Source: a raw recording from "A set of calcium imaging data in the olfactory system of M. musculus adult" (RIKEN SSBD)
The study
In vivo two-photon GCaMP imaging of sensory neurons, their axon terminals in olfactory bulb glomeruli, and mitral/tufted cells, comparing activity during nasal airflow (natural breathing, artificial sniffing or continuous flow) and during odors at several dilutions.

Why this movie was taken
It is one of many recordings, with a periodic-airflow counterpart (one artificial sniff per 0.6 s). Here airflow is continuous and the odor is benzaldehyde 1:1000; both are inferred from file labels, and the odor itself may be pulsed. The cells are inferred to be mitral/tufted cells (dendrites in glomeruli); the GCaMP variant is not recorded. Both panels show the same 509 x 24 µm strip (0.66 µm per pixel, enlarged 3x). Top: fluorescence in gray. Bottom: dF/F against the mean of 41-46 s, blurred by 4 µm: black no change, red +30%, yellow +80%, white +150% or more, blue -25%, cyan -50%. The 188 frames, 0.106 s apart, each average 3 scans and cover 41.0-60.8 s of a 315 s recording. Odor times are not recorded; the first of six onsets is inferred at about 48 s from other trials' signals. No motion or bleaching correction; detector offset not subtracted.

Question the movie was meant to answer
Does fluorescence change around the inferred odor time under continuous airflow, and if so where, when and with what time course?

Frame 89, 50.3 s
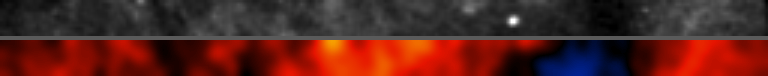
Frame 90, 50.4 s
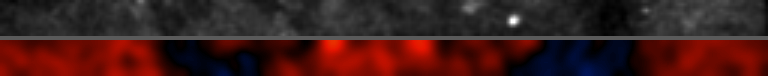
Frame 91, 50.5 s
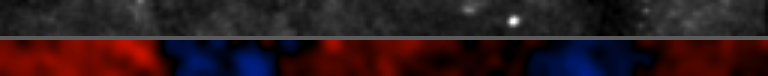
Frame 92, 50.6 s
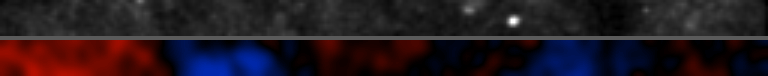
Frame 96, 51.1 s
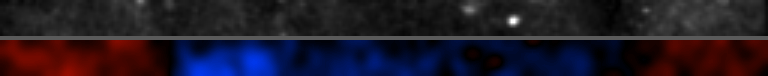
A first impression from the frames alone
Undershoot does not scale with the preceding calcium rise: the weaker responder is suppressed most, and a very strong responder hardly at all. Frames and notes: the tufts 155-225 µm away rise to roughly 75-100%, less than their neighbours, yet fall 15-19% below their mean (more than 25% in the core) and need about 8 s to recover. Tufts beyond the gap exceed 150% and show no sustained undershoot. The strong responders 80-135 µm away fall about 10-12%, and those nearest the spot recover by about 52.3 s. The borders stay fixed and the notes report the same pattern in the periodic-airflow counterpart. Inference: suppression that scaled with calcium load, such as an activity-driven hyperpolarising current, bleaching or generic indicator kinetics, would not predict this order. Glomerulus-specific inhibition, or removal of a tonic drive that only some glomeruli have, would. A local vascular or absorption change is not excluded.

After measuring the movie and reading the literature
Post-odor quieting does not track response size
In one strip of a mouse's olfactory bulb, two of five odor-excited patches stayed dimmer than before for about eight seconds after a brief odor while a patch with a response of similar size did not, in both of two recordings, so response size alone did not set the quieting.

What cannot be settled comes first. These movies hold one odor presentation each from one strip, without a red reference, glutamate signal or drug, so the cause is untested.

What is seen: after about one second of strong odor response, two of five responding tufts, B and C, fall below their earlier brightness for roughly eight seconds. In the colour map B falls 15.5% and C 9.4% at 51-53 s; D dips for about two seconds; F does not fall. The periodic-airflow movie repeats this, with F at +12.9%. The observation is confirmed in two of two movies.

Its wording needs trimming. The weakest responder, E, falls little, and five tufts show no rank relation (-0.1 and +0.2); five are too few to prove independence. F exceeds B in total response but not C or D. The safe statement is that response size alone did not set the undershoot. B's lead over C depends partly on offset, while B and C against F survives every black level tried. Within B and C, undershoot follows response column by column, perhaps because brighter columns hold more dendrite, though a local load effect would look the same.

Is this lost activity or dimmed light? In B and C shared flicker falls to 0.45-0.59 of its earlier size, more than the mean (0.66-0.76); in A, D, E and F it does not fall. Uniform dimming is improbable in three of four cases (P 0.02, 0.004, 0.005) but not excluded for B under periodic flow (0.06). C's sniff-locked rhythm falls to about a third and returns; E's does not change. Against a tidy story, B's rhythm shows no clear loss, and D's fluctuations grow while it is dim. Averaging three scans, smoothing and the chosen baseline cannot make an eight-second fall confined to certain tufts; no pixels clip to black there, and the field is stable. Reduced activity is favoured, at about 75%.

Why B and C? Tonic activity alone fails: F matches B's baseline and, in continuous flow, its flicker, yet does not fall. By inference, local inhibition, reduced sensory drive or differing conductances remain. Published dual imaging usually finds reduced glutamate with such suppression (PMC8059884), so input loss deserves at least equal weight.

The nearest paper, PMC13066794, already describes seconds-long post-odor activity in mouse mitral/tufted glomeruli as an inverted afterimage. What is left is the mismatch between tufts and C's transient loss of sniff-locking. The source paper was not found. This is a small, sound new case of a known kind; the remaining five presentations, dilutions and sensory-axon recordings would test it.

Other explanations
1. Reduced sensory input after adaptation. About 35% as leading mechanism. For: C loses sniff-locked signal; PMC8059884 finds MT suppression usually accompanied by less glutamate. Against: D, a strong responder, gains sniff-locked signal (0.7-2.0 to 1.9-3.1). Not tested.

2. Local inhibition (granule or periglomerular). About 30%. For: glomerulus-specific order, F spared. Against: nothing measured here separates it from rival 1. Not tested.

3. Intrinsic calcium-driven hyperpolarisation with different strength per tuft. About 15%. For: within-tuft scaling. Against: one load rule for all tufts misorders B and F.

4. Floor effect: only tonically active tufts can fall. About 25% as a contributor to any of the above. For: B has the brightest, most fluctuating baseline in main. Against as sufficient: F matches B and does not fall; C falls with a small baseline fluctuation in main (1.0).

5. Vascular dimming or absorption. About 7%. For: slow time course; periodic B not excluded (P 0.06). Against: fluctuations fall more than the mean in the other three B/C cases, C's rhythm falls to about a third, edges follow tufts. No red reference.

6. Bleaching, drift or focus. Under 3%: recovery in 8 s, spot fixed, F unchanged.

7. Offset, display or excerpting. For B deeper than C: possible, about 25%. For B and C versus F: under 3%, since an offset cannot change sign and the order survives added black levels of 0-40. Averaging three scans and smoothing cannot make an eight-second fall. The 41-46 s baseline could mislead if unusually bright, but 46-48.7 s agrees (B -0.6%, C -0.8%).

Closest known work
Nearest: PMC13066794 (opened; iScience 2026), two-photon imaging of mitral/tufted glomerular dendrites in Thy1-GCaMP6f mice, 5-s odors. Same: post-odor activity is anticorrelated with the odor response and lasts seconds; suppression after offset is discussed, with local inhibition and adaptation proposed. Differs: population vectors; the passages read do not plot undershoot against response size per glomerulus, nor sniff-locked signal, nor use controlled airflow. Left as new: the B/C versus F mismatch and C's transient loss of sniff-locking. F's mismatch sits uneasily with a simple inversion of the odor response.

PMC8059884 (opened): glutamate and calcium in MT glomeruli; suppression usually accompanies reduced glutamate. Suppression scored only to 0.5 s after offset.

PMC13116878 (opened): stable glomerulus-specific basal activity, partly airflow-driven and cholinergic. No short post-odor undershoot in passages read.

PMC11908152 (opened): heterogeneous MT suppression with concentration; intra- and interglomerular inhibition.

PMC3610170 and PMC6397952 (opened): no matching undershoot in passages read.

PMC4463813 (abstract only): mitral afterhyperpolarisation.

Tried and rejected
Drift and focus, repeated frames and saturation, clipping to black, bleaching and display offset. Uniform dimming is disfavoured, not fully excluded: periodic B gives P 0.06 in gray. The general inverse rule was rejected because E contradicts it. Baseline activity as sole predictor was rejected because of F. One shared loss of drive was disfavoured: pre-odor B-F correlation in main is only 0.35 and F keeps its fluctuations. A sniff-locking loss in B was looked for and not found.

